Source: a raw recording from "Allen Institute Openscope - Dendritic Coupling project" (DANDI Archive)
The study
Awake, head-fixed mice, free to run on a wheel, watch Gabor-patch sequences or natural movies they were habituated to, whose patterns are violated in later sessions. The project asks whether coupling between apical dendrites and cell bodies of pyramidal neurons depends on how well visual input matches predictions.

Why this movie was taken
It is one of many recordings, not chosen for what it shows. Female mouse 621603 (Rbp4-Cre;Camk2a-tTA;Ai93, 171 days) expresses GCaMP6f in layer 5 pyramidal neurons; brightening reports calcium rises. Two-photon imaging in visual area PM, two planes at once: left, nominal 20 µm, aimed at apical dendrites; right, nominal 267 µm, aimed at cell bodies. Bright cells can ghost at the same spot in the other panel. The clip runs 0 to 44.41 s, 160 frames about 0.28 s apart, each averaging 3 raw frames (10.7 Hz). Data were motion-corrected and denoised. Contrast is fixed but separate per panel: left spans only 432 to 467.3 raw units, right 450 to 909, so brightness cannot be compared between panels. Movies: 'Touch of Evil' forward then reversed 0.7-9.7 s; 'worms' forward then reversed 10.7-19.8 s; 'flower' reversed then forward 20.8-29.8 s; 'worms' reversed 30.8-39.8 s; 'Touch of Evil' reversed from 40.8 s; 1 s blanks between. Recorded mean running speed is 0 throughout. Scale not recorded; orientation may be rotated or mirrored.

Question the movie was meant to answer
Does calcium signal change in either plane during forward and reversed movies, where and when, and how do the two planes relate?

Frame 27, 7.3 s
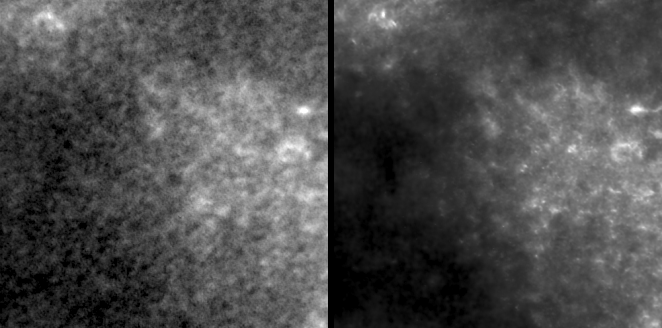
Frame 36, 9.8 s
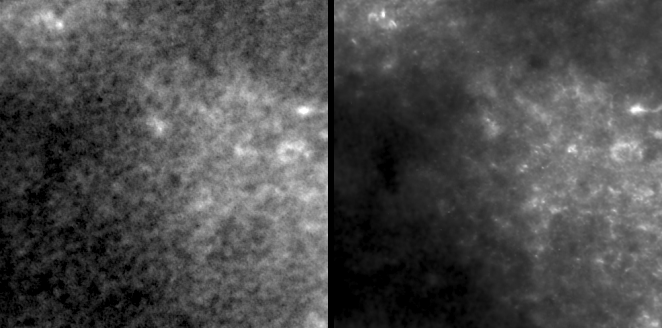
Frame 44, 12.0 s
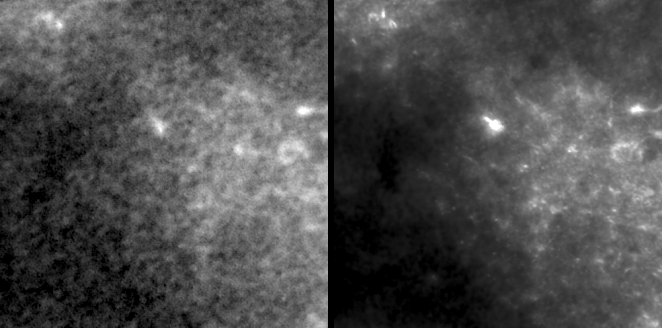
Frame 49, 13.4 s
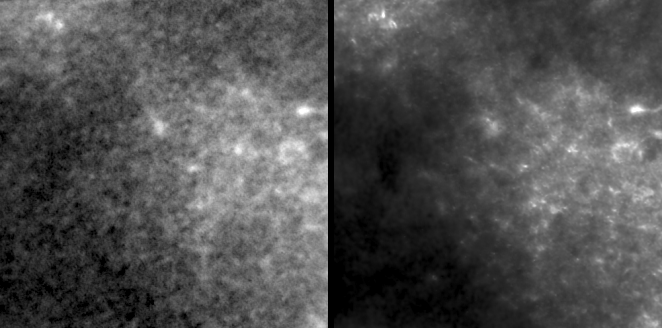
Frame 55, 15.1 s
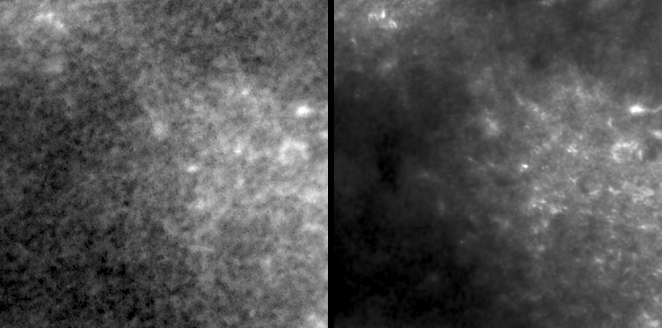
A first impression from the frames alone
The 2.8 s ghost spread equals about 30 raw frames on each side. The notes find superficial plateaus from about 2.8 s before to 2.8 s after deep bursts. At 10.7 Hz this is about 30 raw frames each way. A denoiser that predicts each frame from about 30 frames before and 30 after, as DeepInterpolation commonly does, would give this symmetric spread; the background does not say which denoiser was used. If so, sub-second tuft-soma timing from weak planes in this dataset would be unsafe, and apparent tuft leads could be created by processing.

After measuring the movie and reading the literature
Denoising probably smears neuron flashes backward in time
Faint glows that seem to begin almost three seconds before a neuron fires are very probably made by noise-removal software that borrows light from about 30 camera frames before and after each frame, so early "dendrite" signals in the faintest of these films cannot be trusted for timing.

The decisive test, comparing raw with denoised frames, could not be run, so the mechanism below is inferred from timing.

A layer 5 cell near the inner edge of the bright field fires one strong burst, peaking at 11.7 s. In the superficial plane the same spot begins to glow at 8.9 s and fades by about 15-16 s. Taken literally, an apical signal would precede its soma by almost three seconds. The pixels confirm the glow but not that meaning.

The superficial trace steps up at frame 33, ten frames before the deep peak, and down at 53-57. Its shape matches the deep cell during the plateau and not outside it. The deep panel steps at the very same frame, which a tuft-specific prelude would not predict. Superficial signal was raised before 26 of 30 deep events (control 15 of 30). As a moving average of the deep signal it is best fitted by 30 raw frames each way; one-sided windows do worse and mismatched sites show nothing, although only 13 of 30 single sites peak near that window. Smoothing clean traces over that window recreates the edge; shorter or longer windows misplace it.

Across six movies the largest early step fell at the predicted lag in 282 of 480 events (chance 137), in 11 of 12 panels above chance and 9 after correction; the brightest panel does not show it. Biology should keep its delay in seconds, a network window in frames. From 10.7 to 9.6 Hz the lag stayed at 9.2-9.4 displayed frames and lengthened from 2.58 to 2.93 s; fixed time is disfavoured (P 0.002), with only two mice at the slower rate.

One expectation failed: within panels, weaker events do not leak more (0 of 12 panels). The trend exists only between panels.

I conclude that a denoiser drawing on about 30 frames each side makes the plateau, acting on a faint event that is probably crosstalk. DeepInterpolation is likely, but the record names none and its paper was unavailable. The clip's own 3-frame averaging cannot reach that far.

In this clip superficial half-rise leads deep by a median 1.7 s in 17 of 17 usable sites; in the three movies with the most usable sites apart from this one or with bright superficial planes (744, 5450, 888) it leads by about one frame. Tuft-soma order should not be read from the faintest planes. That long denoising windows over-smooth is in print (DeepVID v2; SUPPORT makes a related point); only the measured edge and false lead in this dataset were not found. It is an artefact, useful as a caution rather than as biology.

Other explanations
1. Real slow tuft plateau before somatic bursts (about 3%). For: superficial location, visible shape. Against: the deep panel shows the same early edge at the same frame; self-aligned events in other mice show it; lag scales with frame count.
2. Ordinary crosstalk without temporal smoothing (about 1% alone). Explains place and shape, not onset 2.5 s early; unsmoothed r 0.38 against 0.55. Likely the source of what is smeared.
3. Slow GCaMP decay (<1% for the pre-event part). Contributes to the tail, cannot precede onset.
4. Stimulus-locked response (about 1%). The step at 8.94 s is not at a film boundary (9.7 and 10.7 s), and the edge is aligned to bursts at many times.
5. Another filter with the same support, such as a 61-frame mean or another network (about 15%). A plain running mean alone is disfavoured because bright events stay sharp. Same consequence for timing.
6. Clip preparation (3-frame averaging, shrinking, 8-bit display, excerpting; <1%). Averaging 3 raw frames moves signal by at most one displayed frame; shrinking is spatial; a fixed display scale cannot move signal in time; excerpting cannot make event-aligned steps inside the clip. The authors' denoising, upstream, can and is the proposed cause.

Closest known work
NEAREST OPENED: PMC11519979 (DeepVID v2): says existing self-supervised denoisers typically require many input frames, which leads to over-smoothed traces and poor temporal resolution, and compares 7-frame with 127-frame inputs including DeepInterpolation. Same: long windows smear time. Different: voltage imaging; no pre-event edge, two-plane ghost or tuft-soma timing in the passages read. What is left as new is only the measured ±30-frame edge and false superficial lead in this dataset.
PMC10555843 (SUPPORT, opened): DeepInterpolation and DeepCAD-RT predict a frame from past and future frames and become strongly biased when dynamics are fast relative to imaging rate.
PMC9931589 (DeepCAD-RT, opened): DeepInterpolation outperformed at low SNR; no pre-onset plateau in passages read.
PMC12552699 (FAST, opened): motivates avoiding over-smoothing.
PMC9249232 (risk of bias in denoising; abstract opening only): general warning.
PMC8833814 (DeepInterpolation, Lecoq 2021): not available; 30 frames each side as its usual setting is recalled, not verified.
PMC10192216, PMC10860604 (opened): same programme, different dataset. PMC6974354 (L5 soma-tuft coupling; abstract only): the biology such timing would serve.

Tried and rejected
Fixed-time biological prelude: disfavoured by frame rate. One-sided windows: fit worse. Mismatched-site null: nothing at ±10. Event-by-event dependence on signal-to-noise: tested and NOT found within any of 12 panels. Per-site window fit outside the main movie: mostly uninformative (2, 2, 6, 2 and 3 of 30 sites at 8-11). Superficial-triggered deep averages in the main movie: not usable. Edge fits in weak-ghost panels (5450, 4610): unstable. Not runnable: raw versus denoised, synthetic injection into raw data. Limits: bootstrap over events, not mice; two mice at the slower rate; signal-to-noise estimated from already denoised traces.

